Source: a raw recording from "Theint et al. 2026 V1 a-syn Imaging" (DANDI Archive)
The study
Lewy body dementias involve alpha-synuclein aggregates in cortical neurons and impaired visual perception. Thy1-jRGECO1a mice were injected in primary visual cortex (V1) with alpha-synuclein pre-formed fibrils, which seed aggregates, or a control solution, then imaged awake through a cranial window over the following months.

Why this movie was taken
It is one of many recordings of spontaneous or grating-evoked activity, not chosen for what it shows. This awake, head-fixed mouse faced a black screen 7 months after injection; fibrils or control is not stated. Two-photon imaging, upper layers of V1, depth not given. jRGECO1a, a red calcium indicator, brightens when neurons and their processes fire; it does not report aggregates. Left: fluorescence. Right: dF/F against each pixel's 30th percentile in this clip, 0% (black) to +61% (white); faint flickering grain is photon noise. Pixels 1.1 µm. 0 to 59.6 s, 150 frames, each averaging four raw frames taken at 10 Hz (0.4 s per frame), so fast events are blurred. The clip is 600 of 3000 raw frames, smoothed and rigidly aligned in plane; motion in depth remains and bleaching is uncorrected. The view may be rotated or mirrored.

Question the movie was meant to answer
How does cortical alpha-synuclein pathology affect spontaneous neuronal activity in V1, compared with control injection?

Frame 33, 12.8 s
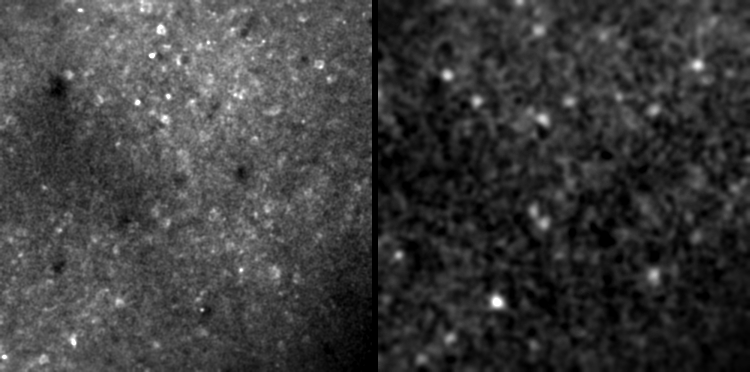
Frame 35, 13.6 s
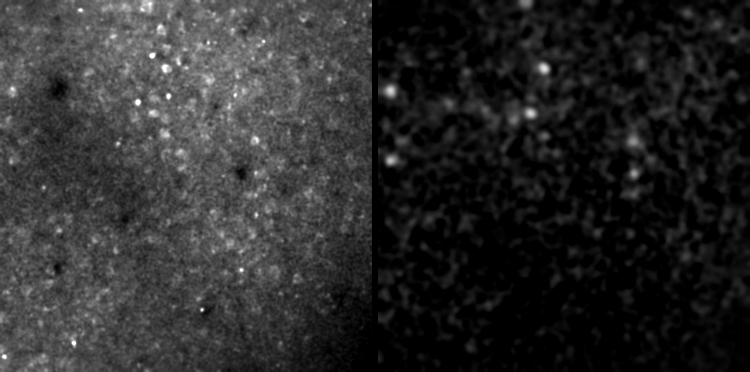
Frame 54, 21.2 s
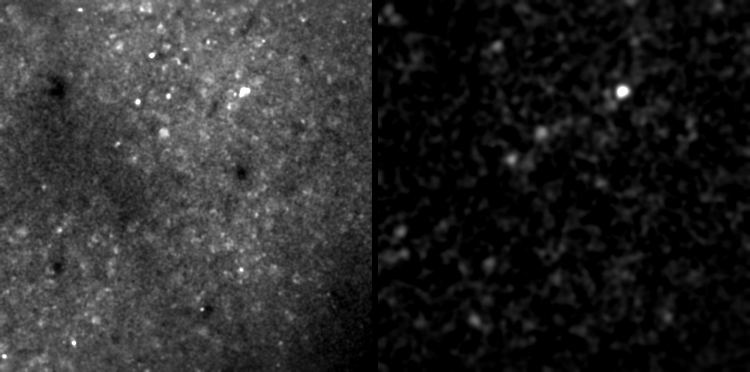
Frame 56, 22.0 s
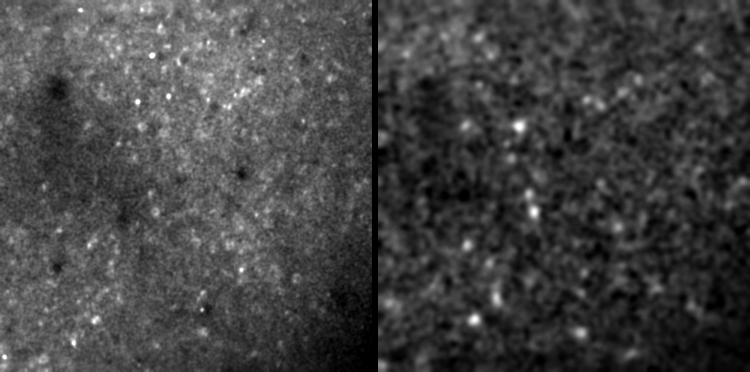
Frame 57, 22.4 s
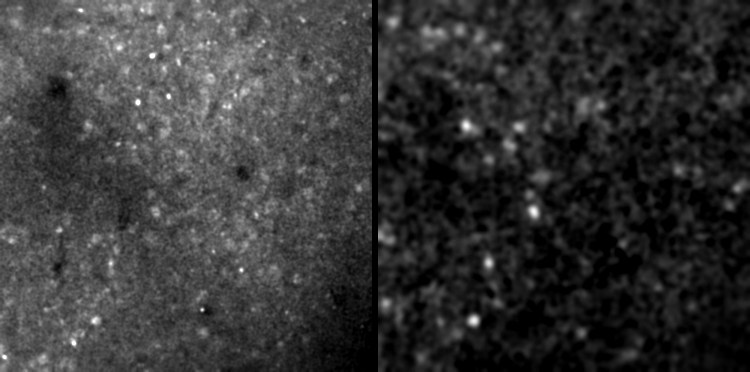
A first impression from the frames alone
The 12.8 s group partly reassembles at 48.4 to 49.2 s: at least five of the same cells return about 36 s later. The notes describe membership as shifting, but five positions raised at 12.8 s match positions raised at 48.4, 48.8 or 49.2 s. The mid-field member is also the lower cell of the close pair in the 22.0 to 22.4 s event. Two other cells from 12.8 s, one low in the field and one in the upper middle, reappear together at 56.4 s. Recurring ensembles are known in mouse visual cortex from other work, so this would be a repeating internal pattern at a black screen rather than random recruitment. Matching was by eye on selected frames, and cells that are active often will overlap by chance.

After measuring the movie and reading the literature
Some cells from one burst fire again later
In one clip of an awake mouse facing a black screen, about 6 of 20 visual-cortex cells active around 12.8 s were active again near 48.4 s, more than cell rates alone predict for that chosen pair of moments, but usually not more than the best match expected anywhere in the clip.

The tests that matter most came out mixed or cannot be run. Allowing for the choice of any later window, the overlap passes at 1 of 7 thresholds. Full-recording deconvolution, fibril against control mice, and behaviour records are not available.

What is seen: cells bright at 12.8 s are bright again at 48.4-49.2 s. Five of 5 named positions match within about 3 px; 4 of 5 are clear in soma traces, one is weak. Automatic onsets give 6 shared of 20 at z 3.5, 5 of 23 at z 3 and 3 of 12 at z 4. The first event has the five in one 0.4 s frame; the second spreads them over two. The reader's pair identity is partly wrong: the lower cell of the 22 s pair is the upper cell of the 12.8 s pair.

For this named pair, overlap exceeds a shuffle preserving each cell's onset count and each frame's size at 5 of 7 thresholds (p 0.004-0.044), and exceeds swaps for nearby cells of similar rate. But the pair was picked by eye. Windows near 57-58 s share as many cells at several settings, the strongest-overlap pair is another one, and frame 33 alone does not exceed shuffled synchrony. Clip-wide reuse appears with about 500 onsets and is absent when only the 307 or 134 strongest are kept. In other movies it is clear in 0 of 5 and weak in 2 of 5, though a planted repeat shows the summed test can miss one repeated pair.

Optics explain little. Displacement is small and unrelated to activity. At matched counts, 467 dimmings show no significant reuse where 503 brightenings do; my earlier control with 131 dimmings was uninformative. Activity does follow field brightness (r = 0.56), although the excess survives regressing it out. Averaging four frames could turn a rapid sequence into apparent co-activation; it could not make the same cells return.

The narrow claim kept: in this one clip, roughly 3-6 cells are shared between two moments, above rate-matched expectation for that pair. Shared drive is the best guess (about 0.5) over chance and selection (0.38); both mechanisms are inferred. A fixed pattern replayed as a whole is not supported, since 14 of 20 members do not return.

Recurring spontaneous ensembles in awake mouse V1 are established with longer recordings (PMC8376248). Fibril-seeded somatosensory cortex showed no change in resting correlations (PMC8643497). Nothing of substance is left as new. The source paper could not be read, and with injection undisclosed nothing here bears on alpha-synuclein.

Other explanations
1) Chance overlap plus selection of this pair by eye: about 0.38. For: fails the any-window test at 6 of 7 thresholds; an equally good match at 57-58 s; shared cells have 2-7 onsets each. Against: named-pair excess over matched shuffles.
2) Field brightness, neuropil or depth motion lifting the same spots: about 0.08. For: r = 0.56 of active count with brightness. Against: local-background ratio; excess survives global regression; at matched counts 467 dimmings show no significant reuse (p 0.13-0.53) while 503 brightenings do (p 0.008-0.033). The 131-dimming control of a check is uninformative because 134 brightenings show none either, and one of three offsets at 285 dimmings gave p 0.05. Depth motion was not measured directly.
3) Neighbouring cells mistaken for one: under 0.04. Against: centres within about 3 px, similar shapes, position-jitter expectation 0.5 matches against 6. One of the five is offset and weak.
4) A fixed assembly replayed as an internal pattern: below 0.05 as stated. Against: 14 of 20 members do not return, timing loosens, the strongest-overlap pair of windows is another one (56 and 68).
5) A movement or arousal trigger: no behaviour record, not testable; compatible with the best explanation and not a separate share.

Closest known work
PMC8376248 (opened in passages), Long-term stability of cortical ensembles, eLife 2021: awake mouse V1 layer 2/3, spontaneous and evoked; ensembles found within 5 min sessions and followed over weeks, tested against circular-shift surrogates and Jaccard similarity. Same: region, awake state, question. Differs: GCaMP6, static blue screen, mice not described as injected with fibrils in the passages read, clustering at Jaccard above 2/3 against 0.19 here. Left as new: nothing of substance; only the black screen, jRGECO1a and this mouse of undisclosed injection.
PMC8643497 (opened in passages): striatal fibril seeding, awake somatosensory cortex; pairwise correlation raised during whisking, no group difference when stationary. Differs: region and measure; no event-to-event reuse in the passages read.
PMC10346858 (not opened; listing only): V1 ensembles after associative learning.

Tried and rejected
Needed and not possible: deconvolution of all 3000 raw frames, cross-session cell registration, comparison of fibril and control mice, running and pupil records, a depth-motion measure.
Rejected or negative: circular-shift look-elsewhere (p 0.28-0.82) had a null that let each cell's 12.8 s event land in a test window, so it was too strict; redone without it, mostly still negative. Bin offset matters: with bins that split the 48 s event the pair overlap is only 1-3 (p 0.27-0.58). Summed event reuse with the global mode regressed is absent at z 4 (p 0.29-0.55). Only frame 56 exceeds the 95th percentile of shuffled synchrony (14 onsets; limit 11), so frame 33 is not itself a significant synchronous event by that test. By blind spot matching, 48.4 s is tied for best with other windows; 5 or 6 of 132 windows, several overlapping, do as well.
Positive control: a planted 6-cell repeat was found by the maximum-overlap statistic (9 against 3.9, p 0.007) but missed by the summed one (p 0.30), so negative summed results in other movies do not exclude a single repeated pair.
Processing: averaging four raw frames merges events within 0.4 s, so it could turn successive firing into apparent co-activation, but not put the same cells at 48 s. The clip is 600 of 3000 raw frames, so rates, and with them the shuffles, are poorly estimated. Rigid alignment and the 30th-percentile baseline are unlikely to create the match.

